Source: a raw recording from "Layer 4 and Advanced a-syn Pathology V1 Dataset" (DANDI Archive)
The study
Alpha-synuclein preformed fibrils, which seed Lewy-like aggregates, were injected into mouse primary visual cortex (V1), and neuronal calcium was imaged there in vivo: in layer 4 at 3-6 months after injection, and in other mice at an advanced stage of pathology.

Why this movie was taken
It is one of many runs collected to follow V1 activity after injection, not chosen for what it shows. Live Scnn1a-Cre:GCaMP8s mouse 1778, 3 months after injection, 300 µm deep; whether it got fibrils or was a control is not stated. The run is labelled DG, read as drifting gratings; stimulus times are not stored. Two-photon imaging of GCaMP8s, targeted mainly to layer 4 excitatory neurons, brighter when they fire; aggregates are not labelled. Left: fluorescence, fixed contrast. Right: same field, dF/F above each pixel's 30th percentile in this clip, black 0% to white +78%; fine speckle is noise, embossed edges are tissue motion. The clip is 59.6 s, 150 frames 0.4 s apart, each averaging 4 raw frames (10 Hz), cut from a longer run (raw frames 826-1425 of 1500). Frames were rigidly aligned and smoothed; brief events are blurred by averaging. Bleaching uncorrected; scale not recorded; orientation may be rotated or mirrored.

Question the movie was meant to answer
During a visual stimulation run, does GCaMP8s fluorescence in this field change, and if so where, when and how much?

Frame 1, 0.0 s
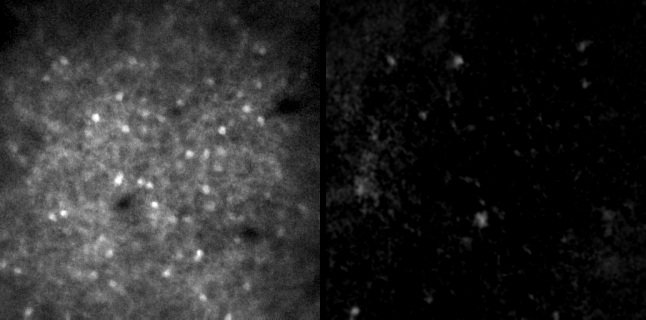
The tissue is a layer of mouse primary visual cortex, where Scnn1a-Cre directs GCaMP8s mainly to layer 4 excitatory neurons. These cells receive visual input from the thalamus and pass it to upper layers. Spikes open voltage-gated calcium channels, and calcium binding brightens the sensor within tens of milliseconds, so brief firing is smeared across these averaged frames. The compact bright bodies are probably somata, set in a hazy neuropil of dendrites and axons; the dark gaps are probably blood vessels, which lack sensor and block light.

The run is read as drifting gratings, which in healthy V1 drive orientation-tuned subsets of cells. The wider study asks whether synuclein seeding alters such activity, but this mouse's treatment is unknown and aggregates cannot be seen.

At this moment the population is mostly quiet. Only a few soma-sized sites stand above their own low baseline, the clearest beside the central vessel, with modest rises elsewhere and a faint, diffuse elevation in the neuropil along one flank. Most of the brightest cells show almost no dF/F, so their brightness probably reflects sensor level or steady resting calcium rather than current firing. Whether a grating is on is unknown.

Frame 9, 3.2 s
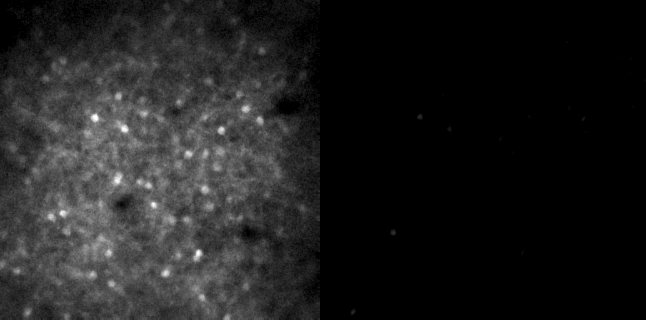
The cells active at the start fall silent, and a partly different group takes over briefly. The soma beside the central vessel fades within about 0.4 s, then between 1.2 and 2.0 s two bright upper somata, a dimmer cell lateral to the vessel and one near the lower margin brighten. The cell at the lower corner rises again with them. Neuropil on that flank lifts at 1.6-2.0 s, as expected if dendrites and axons share the drive. The earlier idea that bright cells mostly reflect steady sensor level needs softening, since some clearly fire.

By 2.8 s nearly the whole field is at or below its own baseline, about a fifth dimmer than at 2.0 s, and at 3.2 s only a few of these somata hold a faint residue, probably calcium still being cleared. The shared drop probably reflects less synchronous input to the neuropil: cell bodies stay sharp, which argues against a focus shift, and they lose less contrast than the neuropil around them loses light, so a fall in illumination could explain only part of it. Without stimulus times, this could be the end of a grating response or spontaneous activity.

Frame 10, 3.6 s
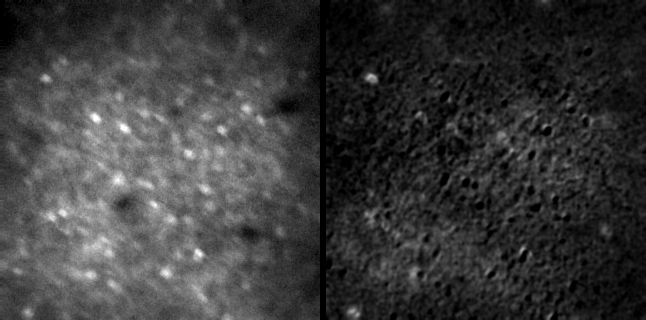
The tissue itself moves within this 0.4 s, probably because the mouse moved, while neuropil fluorescence rises by about a third across most of the field. Many somata smear obliquely and turn into dark holes or half-rimmed spots in dF/F, so these apparent losses reflect displacement or defocus, not cells falling silent. The vessels stay almost in place, so any net sideways shift is small; jitter within the average and some change in depth are both possible.

The neuropil lift is harder to dismiss, since sideways blur redistributes light but should not brighten broad areas. It is strongest below the central vessel and toward the opposite upper flank, and may reflect a shared burst of input to dendrites and axons. In other mouse V1 recordings, running onset briefly depolarizes V1 (PMC5883328) and moving gratings drive strong neuropil responses (PMC5519560), so movement or a grating onset could each produce it; a depth change could mimic either. One upper-flank soma, barely visible before, now stands out, and the lower-corner cell strengthens; both are probably firing, though either could have shifted into focus.

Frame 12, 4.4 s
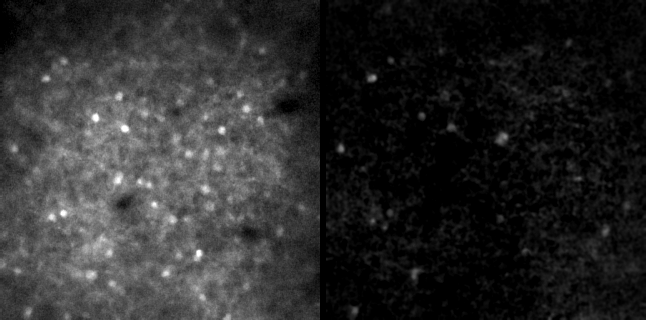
The tissue settles and the shared neuropil lift dies away, leaving a small set of separately active cells. At 4.0 s most somata are compact again while the neuropil stays raised, so sideways blur alone cannot explain the lift. A brief burst of shared input, perhaps linked to movement, is now more likely, though some dark holes remain at 4.0 s and a lingering depth offset is still possible. By 4.4 s most neuropil is back at baseline, with only a faint residue on the flank away from the lower-corner cell.

The upper-flank soma is brightest at 4.0 s, when it is compact, which favours real firing over displacement. The two bright upper somata and a lower-margin cell also peak then and fade by 4.4 s, as firing slows and calcium is cleared. A dim soma between the upper cells and the opposite flank holds its signal better, probably through continued spiking, and a cell at the lateral edge newly brightens at 4.4 s. Several cells that looked lost at 3.6 s are bright again, confirming displacement or defocus.

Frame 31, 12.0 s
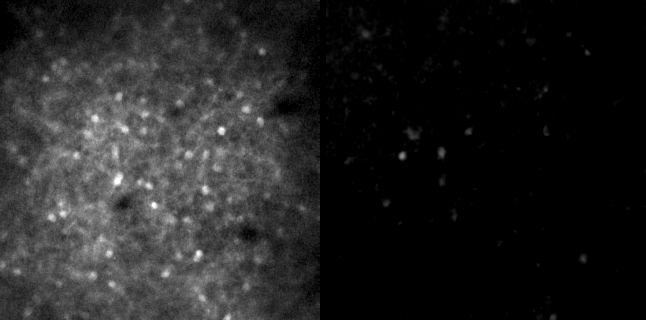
Activity passes through different layer 4 cells before the whole population falls quiet. The tissue blurs again at 4.8 s without a neuropil rise, so movement by itself does not reliably bring a lift. By 5.6 s a soma just above the two bright upper cells fires strongly, with faint thin lines leaving it that are probably dendrites carrying calcium from spikes or synaptic input. It has largely faded by 7.2 s, whereas a soma further out on the lower-corner cell's side, which starts with it, peaks at 6.8-7.2 s, stays bright to 8.0 s and is nearly gone by 9.6 s. The dim soma noted earlier holds to 6.8 s, supporting continued spiking. A cell lateral to the central vessel dominates at 9.6 s. Such differing bouts suit cells with different tuning or inputs, but spontaneous firing could do the same.

By 10.8 s nearly all neuropil is below its own baseline, having lost about a quarter of its fluorescence within 0.8 s while cell bodies stay sharp. Shared input has probably dropped, perhaps between gratings or with lower arousal; defocus is unlikely. Neuropil partly recovers at 11.6 s and dips again at 12.0 s, when only a few somata rise weakly above it.

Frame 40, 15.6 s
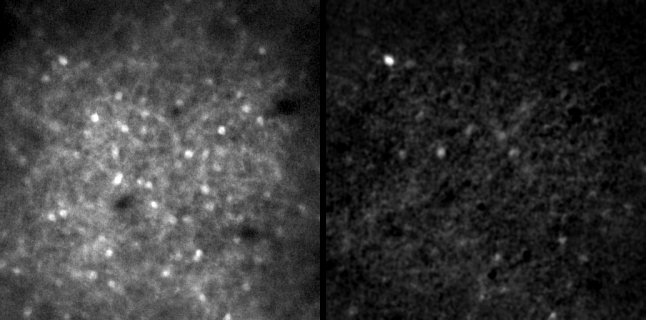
A small mid-field group of layer 4 neurons fires through this interval, on a neuropil background that rises twice with an abrupt collapse between. One soma jumps at 12.4 s and stays bright to 14.4 s, while its neighbour is weaker until a sharp rise at 13.6 s. Both are strong at 14.0 s and fade by 15.2 s, so their drives overlap but are not identical. A more distant upper soma peaks briefly at 13.2 s. Neuropil is raised from 12.4 to 14.0 s, with somata compact throughout, then loses nearly a fifth of its fluorescence within 0.4 s at 14.4 s, so a transient shared input is more likely here than displacement.

At 15.2 s the tissue blurs slightly, and at 15.6 s, when it is sharp again, neuropil lifts almost everywhere. Lows at 2.8, 10.8 and 14.8 s and recoveries at 3.6, 11.6 and 15.6 s sit on a 4 s grid, with one low missing. Other grating runs in this data set, from this mouse and three others, show the same 4.0 s neuropil cycle, so repeated grating trials are now a better explanation than movement, although the stimulus times are not stored. A barely visible soma near the upper lateral edge flares within the same 0.4 s, probably by firing.

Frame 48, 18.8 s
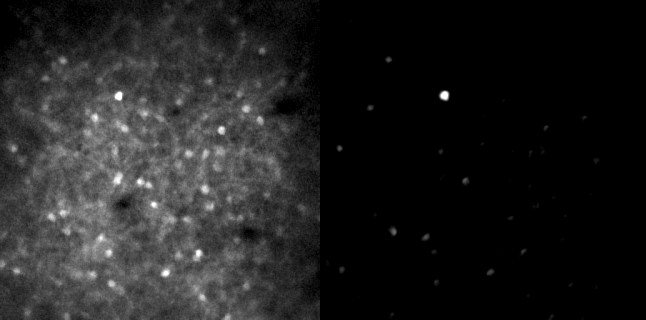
The shared neuropil burst peaks and collapses, and firing narrows to a few layer 4 neurons, then mainly one. At 16.0 s neuropil is brightest, especially toward the lower margin, while somata are compact, so shared input is a better explanation than displacement. It has largely faded by 16.8 s. The upper lateral soma stays bright and compact until 17.2 s, then dims gradually, which favours real firing. A neighbour below it, a cell beside the central vessel, one at the opposite lateral edge and one near the lower margin all rise within 16.0-16.4 s, as a common drive would produce, but they last differently: the lower cell drops within about a second while the neighbour and the vessel-side cell hold to 18.0 s.

The soma above the two bright upper cells, the one that fired at 5.6 s, starts at 17.2 s and is very strong by 17.6 s, with a thin curved process, probably a dendrite, lit beside it. It is still bright at 18.8 s, when nearly all neuropil is below baseline and the other cells are weak. Sustained spiking from its own selective input is likely. The low itself falls 4 s after the last, with cell bodies sharp, so it probably belongs to the same trial-like cycle.

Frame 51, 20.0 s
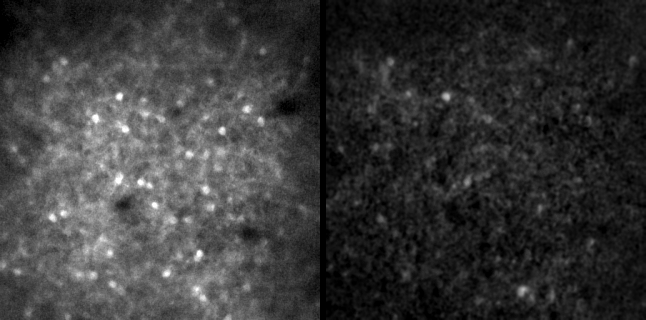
The strongly firing upper soma winds down while shared neuropil activity returns. Its signal is already lower at 19.2 s and falls stepwise to a modest residue by 20.0 s. A decline over about a second suits spiking that slows or stops, with calcium then being cleared. The neuropil stays below baseline at 19.2 s, so the cell begins to fade before the wider tissue brightens.

At 19.6 s the neuropil lifts first around the central vessel and on the upper flank beside the fading cell, then by 20.0 s weakly across nearly the whole field. Somata stay compact, and were equally sharp during the preceding low, so renewed shared input to dendrites and axons is more likely than motion or a return to focus. The rise comes 4 s after the one at 15.6 s and needs no visible movement, which strengthens the case for repeated grating trials. One lower-margin soma brightens newly at 20.0 s, probably by firing; few others stand out, so most of this drive may be subthreshold or axonal.

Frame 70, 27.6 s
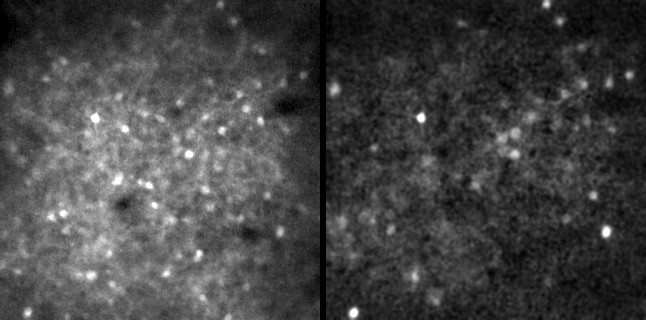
Layer 4 goes from a shared neuropil plateau, through one brief dip, to a wider set of active neurons recruited at different times. At 20.4 s the lower-margin soma is very bright and a soma between two vessels flares with it; both decay over a second or two. Neuropil stays raised at 21.2 s, dips by about a tenth for a single 0.4 s at 22.4 s and rebounds at 22.8 s. One upper-margin soma, already rising at 21.6 s, holds its signal through the dip, peaks near 24.4 s and then weakens, so it has a separate drive.

One of the two bright upper cells switches to strong activity within the 0.4 s of the rebound and stays bright to 27.6 s, through neuropil falls and rises, which suggests repeated or sustained spiking; its partner fires only briefly near 26.0 s. In a mid-field cluster, one soma is bright at 24.0 s and dims as two close neighbours brighten by 27.6 s, perhaps through partly shared input. The lower-corner cell strengthens by 26.4 s, when slight motion textures the tissue. At 27.6 s it and a lateral-edge soma are bright and compact, favouring firing, while upper-flank cells join more weakly amid patchy neuropil activity.

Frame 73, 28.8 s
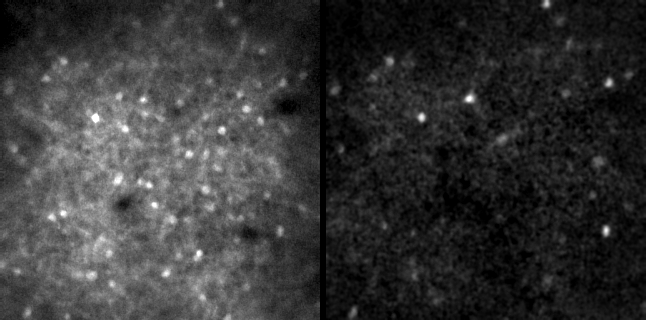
Layer 4 eases back from a shared peak, and a new neuron then fires. Neuropil is patchily raised at 27.6 s and falls by about 8% to 28.8 s, amid slight motion texture at 28.0 s, but stays modestly above its own baseline over most of the field, so shared input has weakened rather than stopped. The mid-field cluster fades with it: its three somata are still lit at 28.0 s, and only one elongated patch remains by 28.8 s. The lower-corner cell also declines over about a second, as expected when spiking slows and calcium is cleared.

The persistent upper cell and lateral-edge soma stay bright, weakening only late, while an upper-flank soma peaks at 28.0 s. At 28.8 s a soma in the upper tissue abruptly brightens. It lies close to the one active near 5.6 and 17.6 s but is a separate cell, a few soma widths nearer the middle of the field, and the earlier cell stays near its baseline. Near neighbours thus fire in different bouts, which fits the salt-and-pepper mixing of orientation preferences known in mouse V1 (PMC5519560), although tuning is not tested here.

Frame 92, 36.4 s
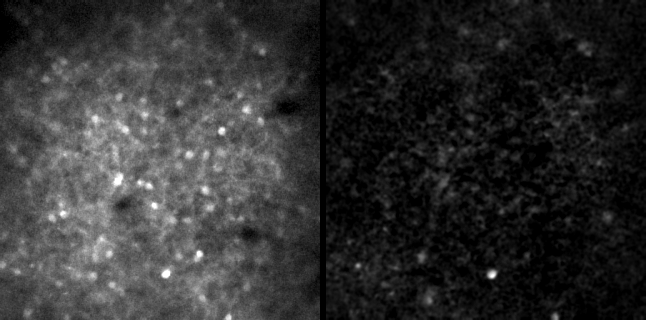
Layer 4 sinks into another deep shared quiet while firing passes to one persistent neuron. The soma that flared at 28.8 s and the long-active upper cell are both fading by 30.0 s and back near baseline by 30.8 s. A soma beside the central vessel, also active near 17 s, is bright at 30.0 and 31.2 s, then weak by 32.8 s, when the soma between the two vessels has taken over briefly.

By 32.4 s a lower-margin soma is very bright, and it stays so to 36.0 s while the neuropil drops below baseline almost everywhere. Sustained spiking from selective drive is likely. Its neighbour shares a weak rise at 30.0-30.4 s but is then bright mainly at 34.0 s, so they share only part of their timing.

The neuropil sinks slowly from about 32 s, then loses about a sixth of its fluorescence between 34.0 and 34.4 s. Its low at 34.8 s matches those at 2.8 and 10.8 s and lies a whole number of 4 s cycles from them. It begins to recover at 35.2 s and nears baseline by 36.4 s as the lower soma declines. Somata remain compact, favouring a real loss of shared input, probably from a stimulus gap. Scattered faint somata during mild blur at 33.6-34.0 s could instead reflect a small depth shift.

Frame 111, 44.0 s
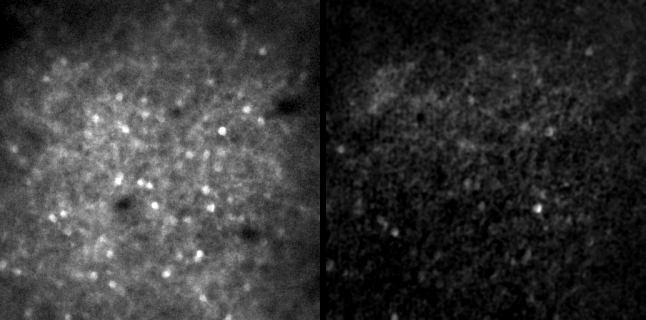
Firing passes through several layer 4 neurons, then shared activity falls into another deep low. The lower soma fades by 38.8 s. A lower soma on the lower-corner cell's side peaks near 38.0 s as another, at the extreme lower margin, builds and is very bright from 38.8 to 40.0 s. The upper soma on the lower-corner cell's side that fired at 15.6-17.2 s takes over at 39.6-41.6 s, followed by a lateral-edge cell at 41.6-42.4 s. This staggered order fits separate drives, whether grating-evoked or spontaneous.

Neuropil is raised around 39.2 s, but somata look slightly blurred and one bright cell becomes a dark hole at 38.8-40.0 s, so a depth shift may contribute. By 42.8 s only faint somata remain above baseline, and neuropil is lowest at 43.2 s, while cell bodies stay sharp. Shared input has probably dropped, as in the earlier lows on the 4 s cycle; so uniform a loss, reaching the dim tissue margins, could also include a small illumination change.

At 43.6 s neuropil jumps by more than a quarter within 0.4 s, mainly on the upper flank, and the soma between two vessels brightens with it, probably by firing.

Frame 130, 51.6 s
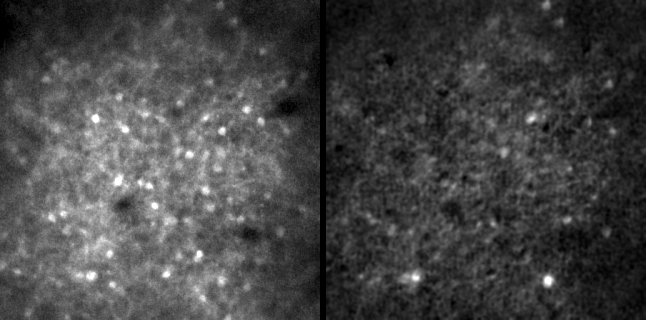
Layer 4 passes activity between small groups of neurons while the neuropil falls nearly silent and rebounds twice, 4 s apart. The soma between the vessels is already dimmer at 45.2 s, when a cell lateral to the central vessel is strongest. A lower-margin soma jumps at 46.0 s and still stands out at 46.4 s as most tissue sinks toward a low at 46.8 s, suggesting selective drive. Neuropil rebounds from 47.2 s, mainly on the upper flank, and a soma there peaks with it at 47.6 s, consistent with local shared input.

Another lower soma is bright at 48.8-49.2 s and near baseline at 50.4-50.8 s as neuropil loses about a fifth of its fluorescence. This low resembles those at 43.2 and 46.8 s rather than exceeding them. Cell bodies stay sharp and lose less contrast than the neuropil loses light, so reduced shared input probably accounts for much of the dip, and defocus is unlikely.

Neuropil rises again from 51.2 s; by 51.6 s the same lower soma and a second one fire strongly. With no blur and regular 4 s spacing, repeated grating trials explain these rebounds better than movement. Dark soma-sized holes include the upper cell last active near 40.4 s, as expected of a silent soma against brighter neuropil.

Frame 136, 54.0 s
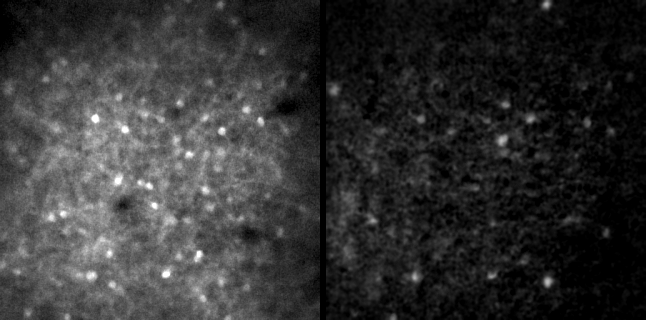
Layer 4 ends its broad neuropil rebound abruptly and returns to sparse firing, led by a small mid-field group. Neuropil stays raised through 53.2 s, with motion texture and dark holes until 52.8 s, then falls over most of the field by 53.6 s, leaving patches on one flank. Shared input has probably dropped. A depth shift may have shaped the earlier lift, but neuropil is still high at 53.2 s, when somata look compact, so it is unlikely to explain all of it.

Within the group, diffuse signal resolves into two adjacent somata at 53.2 s. The lower one is brighter, but the upper leads by 53.6 s and persists at 54.0 s as its neighbour fades, so they probably share some input but spike at different times. Another soma above them appears as neuropil falls, suggesting selective drive.

The two strongly active lower somata decline gradually, the brighter holding to 52.8 s, as expected when spiking slows and calcium is cleared. A lateral-edge cell brightens at 52.4 s and is fading by 54.0 s.

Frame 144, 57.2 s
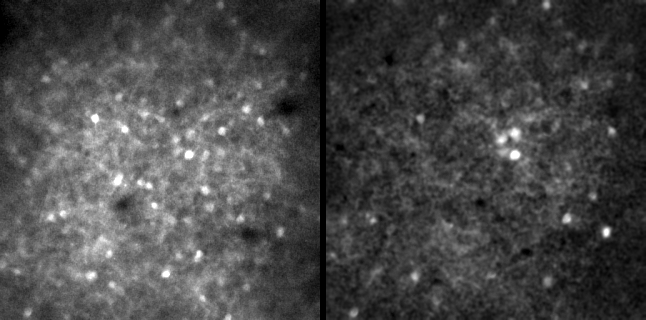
Layer 4 passes through a brief collective low, then recruits a tight mid-field group of neurons that reaches a near-joint burst. At 54.4 s almost all tissue is at or below baseline, and at 54.8 s neuropil is lowest, about a fifth under its 54.0 s level, while cell bodies stay sharp. It is back at baseline by 55.2 s. This low follows those at 46.8 and 50.8 s by whole 4 s steps, so a repeating gap in shared visual input is more likely than a chance depth change.

By 55.6 s a lateral-edge soma fires strongly and stays bright to 57.2 s, suggesting repeated spiking. Within the mid-field group, probably the cluster active near 27.6 s, the soma that led at 54.0 s strengthens by 55.6 s. Another soma below it, to one side of the neighbour lit at 53.2 s, builds gradually through 56.8 s, then jumps at 57.2 s as a third soma, faint until then, abruptly brightens. Such staggered build-up with a shared jump suggests partly shared input, perhaps similar tuning, though local coupling cannot be excluded.

Neuropil and another soma on the lateral-edge cell's side rise at 57.2 s too. The group's compact signals favour firing, but a few dark holes keep a small depth shift possible.

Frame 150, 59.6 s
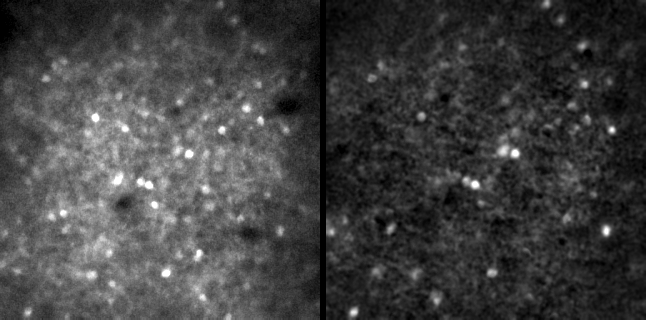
Layer 4 keeps its mid-field group active but passes activity among its members, while a second pair of neurons joins beside the central vessel. The near-joint burst at 57.2 s was not the group's finish: its two upper somata fade unevenly, one recovering briefly at 58.0 s, while the lower one stays at the display limit to the end, so any change in its firing cannot be read. A fourth soma beside it, probably the one briefly lit at 53.2 s, is distinct by 59.2 s. Such staggering favours overlapping but separate inputs over one common drive.

Near the vessel, one soma brightens abruptly at 58.0 s and also nears the display limit; its immediate neighbour, the cell active near 17 and 30 s, builds more slowly to 59.6 s. Adjacent neuropil is faintly raised, perhaps from local shared input or the cells' own processes.

The lateral-edge soma stays bright throughout, suggesting sustained spiking, and the lower-corner cell strengthens. Wider neuropil peaks at 58.0 s, the highest of the clip, and eases only slightly, with no low near 58.8 s where the 4 s cycle would place one; shared drive therefore stays high. Slight motion makes the faint upper-flank changes uncertain. The cycle suggests grating trials, but without stimulus times no single cell's response can be assigned to one.

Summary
Layer 4 excitatory neurons relay thalamic visual input to upper layers. Spiking raises their calcium and brightens GCaMP8s in somata, while neuropil reports pooled activity in dendrites and axons. Over this minute sparse firing by changing cells rode on a field-wide neuropil signal that repeatedly collapsed and rebounded. The deep lows, near 2.8, 10.8, 14.8, 19, 34.8, 43.2, 46.8, 50.8 and 54.8 s, are spaced by multiples of about 4 s, with several beats weak or missing; those at 2.8, 10.8 and 34.8 s are about equally deep. Rebounds take 0.4-1 s. Tissue blur at 3.6, 4.8 and 15.2 s matches the lifts poorly. Some cells fired through quiet neuropil, such as the soma above the upper pair at 17.6-18.8 s and a lower-margin soma at 32.4-36.0 s, which suggests selective drive. A mid-field cluster was active at 27.6 s and again from 53 s, passing activity among its members; a pair beside the central vessel joined from 58.0 s. Neuropil was highest at 58.0 s. Pathology cannot be judged.

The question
Fluorescence clearly changes, so the movie answers whether, where and when; how much is answered partly. Somata across the field change most. The brightest approach or exceed the +78% display limit, so their peaks are not measurable: the soma above the upper pair at 17.6 s, the upper and lateral-edge cells at 27.6 s, the lower-margin soma at 32.4-36.0 s, and the mid-field and vessel-side cells at 58-59.6 s. Somatic bouts last from under a second to several seconds. Neuropil changes are smaller but broad, from about 28% below to 14% above the clip median. In the lows cell bodies stay sharp and lose roughly half as much contrast as the neuropil around them loses light, so defocus is unlikely and an illumination change could explain only part. The 4 s cycle suggests responses to repeated gratings, but stimulus times are needed to prove it.

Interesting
1. Neuropil collapses and rebounds on a 4.0 s cycle, which also appears in five other grating runs, from this mouse and three others. Trial-locked visual drive is the likeliest cause; I am confident of the period, fairly confident of the cause, since a rhythm of the rig is not excluded. Onsets of single somata here are not clearly locked to it. Align the full run with stimulus logs and compare grey-screen runs.

2. Much the same neurons are active near 27.6 and 58-59.6 s: the mid-field cluster, lateral-edge, lower-corner and one upper cell. The pattern correlation between 27.6 and 59.6 s, 0.63, exceeds that of about 99% of frame pairs more than 16 s apart. This could be a repeated stimulus or a recurring ensemble; a return to the same depth is less likely but possible. Correlate population patterns with stimulus logs and depth estimated from a z-stack.

3. Two close upper somata fire in separate bouts, one near 5.6 and 17.6 s and the other near 28.8 s, each while its neighbour is quiet. Different preferred gratings would explain this; confidence is low with so few bouts. Compare their tuning over the full run, and record running and pupil size to separate arousal.

